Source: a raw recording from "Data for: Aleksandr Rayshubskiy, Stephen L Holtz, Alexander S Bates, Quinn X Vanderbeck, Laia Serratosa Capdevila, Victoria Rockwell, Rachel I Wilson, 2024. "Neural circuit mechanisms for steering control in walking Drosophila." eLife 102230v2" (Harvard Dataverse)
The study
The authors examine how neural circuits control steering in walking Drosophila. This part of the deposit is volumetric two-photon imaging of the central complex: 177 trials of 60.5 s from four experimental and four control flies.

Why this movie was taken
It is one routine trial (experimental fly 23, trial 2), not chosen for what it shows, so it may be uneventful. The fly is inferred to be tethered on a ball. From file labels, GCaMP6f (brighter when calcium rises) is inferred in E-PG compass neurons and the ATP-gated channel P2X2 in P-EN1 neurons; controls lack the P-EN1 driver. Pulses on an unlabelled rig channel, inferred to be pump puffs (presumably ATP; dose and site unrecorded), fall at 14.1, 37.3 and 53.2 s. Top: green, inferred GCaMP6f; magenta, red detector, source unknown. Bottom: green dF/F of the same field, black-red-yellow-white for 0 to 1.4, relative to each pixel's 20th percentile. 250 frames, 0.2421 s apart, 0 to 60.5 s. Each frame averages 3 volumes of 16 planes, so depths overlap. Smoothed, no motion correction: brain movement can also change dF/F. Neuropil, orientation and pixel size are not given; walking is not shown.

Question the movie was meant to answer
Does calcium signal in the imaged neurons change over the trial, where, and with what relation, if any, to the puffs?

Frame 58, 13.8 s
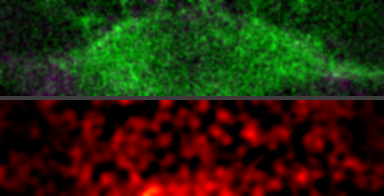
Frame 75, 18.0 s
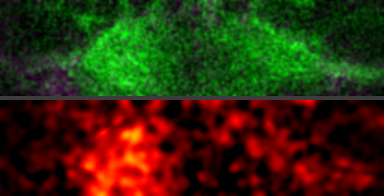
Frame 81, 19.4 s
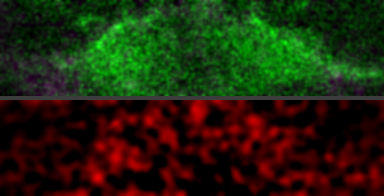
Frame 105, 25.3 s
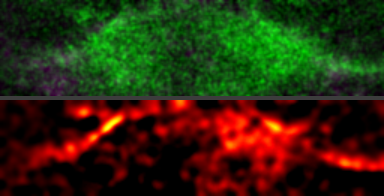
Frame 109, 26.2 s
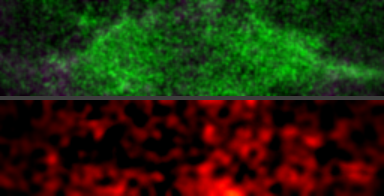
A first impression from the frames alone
After every puff, activity leaves the midline and re-forms in the lobe that was active before it. Seen: this lobe was strong at 12.9 s, weakly raised at 36.7 s and strong at 52.5 s, before the three puffs. After each midline response the same lobe fires again, at about 18.0, 42.5 and 55.4 s. The routes differ. After puffs 1 and 2 the signal first leans past the midline toward the lateral-process lobe (15.3 and 40.6 s). After puff 3 it spreads straight back along the lower edge. Inference: if these are E-PG arbors, the puff may displace the heading bump, and a corrective turn, visual input or a stored heading may bring it back by either direction. Variable routes to one endpoint would fit corrective steering better than simple wearing-off of the drive. Against this, the lobe also fires without recent puffs, and the delays differ (about 4, 5 and 2 s).

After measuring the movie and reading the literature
Compass signal jumps, then reappears where it was
After each of three chemical puffs the fly's compass signal moved to the bottom of its ring and within about 2-5 seconds was seen again in the left lobe it had recently occupied, but across 17 puffs in four movies such returns were no commoner than chance, and the source paper already reports this jump and return.

First, what could not be shown: whether the fly turned. Ball velocity is not in these movies, and the one test of 'return' that can be run came out flat: 11 of 17 puffs in four experimental movies were followed by a return within 30 degrees, against 11.0 expected by chance, with no excess under 18 variants.

The neurons are E-PG compass cells, whose single bump of activity in the ellipsoid body marks the fly's heading (Methods). In this trial all three puffs put that bump at the bottom midline: dF/F reaches about 1.5, 1.6 and 1.7 within about a second, and survives motion correction. Activity then appears in the left lobe near 17.9, 42.5 and 55.5-56.7 s, as the reader said. By angle it touches its pre-puff mean within 9, 0 and 1 degrees, 3 of 3; requiring it to stay for three frames leaves 2 of 3.

Two corrections. Before puff 1 the bump had already slid to the midline; before puff 2 the lobe was weak; before puff 3 it was falling. And opposite return routes are not shown: after puffs 1 and 2 the bump leans slightly across, nearly vanishes, and reappears on the left; net travel is the short way each time.

The left lobe is a frequent stop in this trial. Random windows catch it in 45-55% of cases, and rotating the puff train gives three of three in 8-22%. The chance test is lenient where the bump sweeps much of the ring, so it does not refute corrective turning; it says these excerpts do not demonstrate it.

The displacement is firmer: the same landing place within each movie, 17 of 17 puffs, with a >30 degree shift in 16. Its cause is less secure here than I first thought: in control fly 04, without the P-EN1 driver, 4 of 10 puffs were followed by a rise and a shift. The authors report such jumps as occasional and probably coincidental.

Could processing make this? Display, saturation and in-plane drift do not; projection of 16 planes, a cropped lower ring and 0.24 s averaging could create the dim gaps and distort angles. Red rises with green in the left lobe (r = 0.50), unresolved.

The source paper, PMC12279373, reports the jump, the usual fixed landing place, and a compensatory turn returning the bump in 40% of trials with variable delay. Related returns after visual jumps are in PMC10881393 and PMC10881397. Nothing is left as new. Seen: jump and reappearance. Untested: corrective steering.

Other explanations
1. Ordinary wandering of a bump that spends much of this trial between the left lobe and the midline base. FOR: left lobe >0.25 in 20% of frames; nine onsets; random windows hit 45-55%; 11/17 equals the null. AGAINST: the rotated puff train gives all three >0.4 hits in 8%. As the sufficient explanation of the three-fold pattern: about 60%.
2. Passive wearing-off, the bump relaxing to a cue-anchored heading without a turn. FOR: the response fades in 1-3 s. AGAINST: after puff 2 it reappears at about 5 s, after a dim gap, within a few frames. Not testable without ball data. About 12%.
3. Movement or focus artefact. FOR: edge streaks, up to about 6 px shift, r = -0.37 between left lobe and vertical shift, red channel rising with green. AGAINST: the response survives registration, shift explains 15% of left-lobe variance, the right lobe does not brighten with the left. About 3%.
4. ATP or pressure acting without P-EN1. FOR: control fly 04 rises with a jump in 4 of 10 puffs against about 0% at random times. AGAINST: the paper reports that control jumps are rare and likely coincidental over four flies; experimental movies here respond nearly every time. As the cause of the jump: about 12%.

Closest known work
Nearest, opened: PMC12279373, the source paper: same data set, manipulation, jump and return; it also has walking and DNa02, selects stable-bump trials and pools them. Nothing in the finding is left as new; the dim gap before two of three returns is a detail the text read does not mention.
Green et al. 2019 (cited there as origin of the method and finding; not in the open collection under the id tried, a check, not read): per the source paper, P-EN1 puffs and compensatory turns with less variable delay.
PMC10881393 (passages read): +/-90 deg virtual rotations move the E-PG bump and flies typically turn back to their previous heading; differs in using visual jumps.
PMC10881397 (passages read): cue jumps followed by compensatory turns; P2X2/ATP used on PFL2, not P-EN1.
PMC5440168 (the words searched returned only a recording-solution passage): P-EN angular velocity mechanism per its abstract; no P2X2 return test found.

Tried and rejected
In-plane movement as the cause: rejected for the strong events; depth movement cannot be excluded in this projection. Return 'by either direction': not supported, net travel is the short way in 3 of 3. Return against a within-movie null: no excess in 11 of 17 puffs or in any of 18 experimental variants. Control fly 04 as clean negative: failed, 4 of 10 puffs rise with a jump; my earlier reading by eye of one or two was too low. Unpuffed midline visits as matched control: about five, left lobe >0.3 after two, too few. Puff-free fly 23 trial 24: no clear bump, uninformative. Pre-puff phase is poorly defined at low amplitude, e.g. fly 19 puff 1. Not possible here: alignment to ball velocity, darkness, fixed ball.

